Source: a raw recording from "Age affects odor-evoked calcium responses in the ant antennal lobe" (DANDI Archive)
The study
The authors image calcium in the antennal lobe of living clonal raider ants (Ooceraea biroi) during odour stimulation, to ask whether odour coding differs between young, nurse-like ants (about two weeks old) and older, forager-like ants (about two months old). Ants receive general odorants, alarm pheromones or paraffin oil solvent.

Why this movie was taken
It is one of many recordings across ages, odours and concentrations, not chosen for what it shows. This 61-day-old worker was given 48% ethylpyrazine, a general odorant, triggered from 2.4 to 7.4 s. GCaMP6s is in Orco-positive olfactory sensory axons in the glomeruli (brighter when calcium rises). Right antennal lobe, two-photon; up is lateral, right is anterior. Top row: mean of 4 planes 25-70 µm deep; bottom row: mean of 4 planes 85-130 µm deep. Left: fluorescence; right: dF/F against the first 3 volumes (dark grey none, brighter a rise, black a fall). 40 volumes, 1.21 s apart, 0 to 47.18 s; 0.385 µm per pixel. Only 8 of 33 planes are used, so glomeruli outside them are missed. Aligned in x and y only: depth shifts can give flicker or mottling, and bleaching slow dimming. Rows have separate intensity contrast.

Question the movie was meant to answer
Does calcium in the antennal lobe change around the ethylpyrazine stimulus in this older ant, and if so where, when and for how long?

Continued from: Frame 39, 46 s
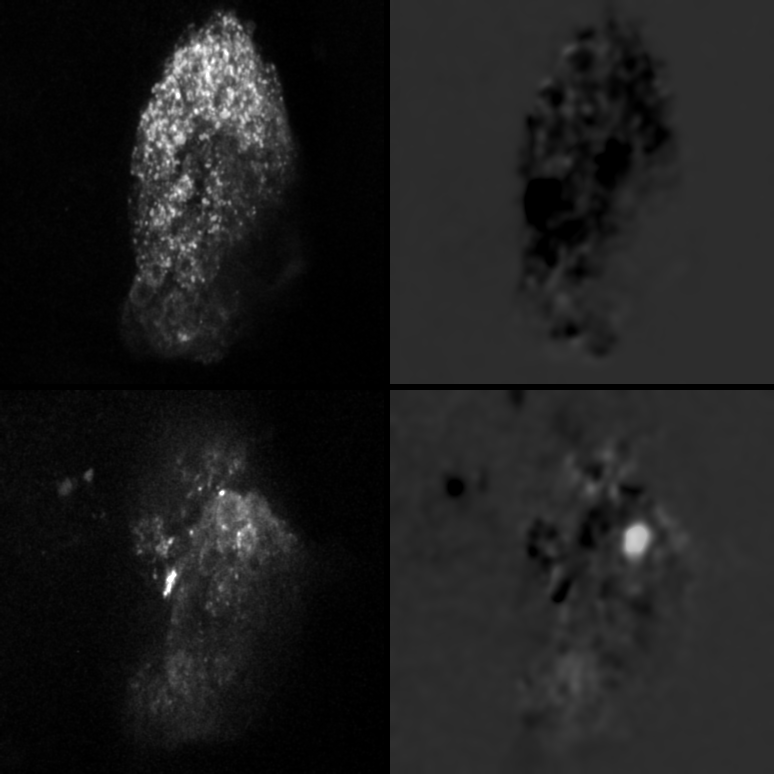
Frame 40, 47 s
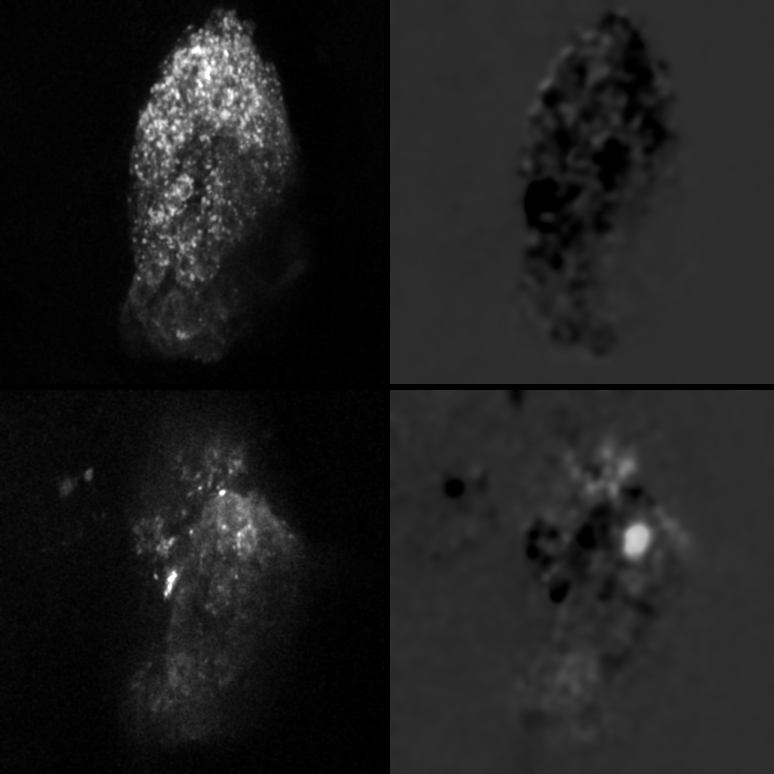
The sensory axons of the responding glomerulus still hold raised calcium in the last volume, almost 40 s after the ethylpyrazine trigger ended. The oval keeps its place at about 135% over baseline, and its outline rounds off again while the brain shifts around it: the lateral strands and the line along the anterior border brighten together, the falls beside them deepen, and the fall at the bright rod changes from a streak to a broader patch.

For this older ant, these planes therefore show one strongly driven glomerulus, or a tight pair, in the anterior deep neuropil. Its calcium rises from about 8 s, is strong by 11 s, peaks near 22 s, falls by some 40% by 39 s and then levels off without recovering by 47 s. Lingering odour driving continued firing is the likeliest cause. A second ethylpyrazine recording from the same ant raises calcium at the same place just as slowly, which supports a link to this odour, although a solvent trial is still missing. The shallow terminals end with patchy falls and no response, though glomeruli outside these planes may have responded.

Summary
Each olfactory sensory neuron in the antenna sends an axon to the antennal lobe, where like-tuned axons share a glomerulus. Odour-driven spikes let calcium into their terminals, which GCaMP6s reports, so this movie follows the lobe's input. At 0 to 2 s the terminals were at baseline while the brain rocked in depth. Ethylpyrazine was triggered from 2.4 to 7.4 s without a clear rise during most of that window. At 8 s a diffuse patch brightened in the anterior deep neuropil, and by 11 s it had become a sharply bounded oval, the size and shape expected of one glomerulus or a tight pair. Its fluorescence peaked near 22 s at about three times baseline, eased to a slightly lower level from 27 to 36 s, fell to about 60% of the peak rise by 39 s and stayed there to 47 s without returning to baseline. The lateral strands and lobe borders brightened and dimmed repeatedly, probably through tissue movement. The shallow terminals showed patchy, deepening falls but no focal rise.

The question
Mostly answered for these planes. Calcium does rise around the stimulus, in the sensory axons of one glomerulus, or a tight pair, in the anterior deep planes. The rise is tentative at 8 s, convincing by 11 s, highest near 22 s and about 40% lower from 39 to 47 s, so it lasts at least 36 s and its end is not recorded. The compact shape and fixed position, held while surrounding tissue shifted, support real calcium rather than movement, and the rest of the deep neuropil dims too little for bleaching to explain the decline. A second ethylpyrazine recording from this ant raises the same site from 8 to 10 s with a similar slow climb, and two other older ants show a strong, lasting anterior deep response. Those ants' calcium already rises by 5 to 6 s, as it does for isopropanol in this ant, so part of the late onset is probably shared odour delivery. This makes an odour link likely, but no solvent trial was compared, and a single older ant cannot show an effect of age. Unseen planes could hold other responses.

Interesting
1. The responding terminals climb for about 14 s, peak well after the trigger and lose only about 40% of their rise by 47 s. In this ant an isopropanol response at the same place fades to baseline within about 12 s of its peak, so slow indicator decay is not the reason. Lingering ethylpyrazine or weak adaptation of these neurons could be. I am fairly sure of the persistence, but not of its cause. An odour sensor at the antenna, longer recordings and lower doses would separate these.

2. One strong input stands out at 48% ethylpyrazine, whereas 48% isopropanol in the same ant drives a broad part of the anterior deep neuropil. This could mean that few receptors detect ethylpyrazine, or that less of it reaches the antenna. I am fairly sure of the contrast for these planes only. A weak rise medial to the oval, strongest at about 27 to 35 s, may be a second, faintly driven glomerulus. All 33 planes, a dose series and solvent trials would test both.

3. A compact fall in the posterior shallow neuropil deepens through the recording, and others develop near the posterior edge of the deep planes. The shallow one begins before any odour response and recurs at the same place with isopropanol and with the repeat trial, so bleaching or drift during scanning is likelier than suppressed firing. Inhibition is not excluded, but I have low confidence in it. A recording with no odour, plus a calcium-insensitive marker, would test it.

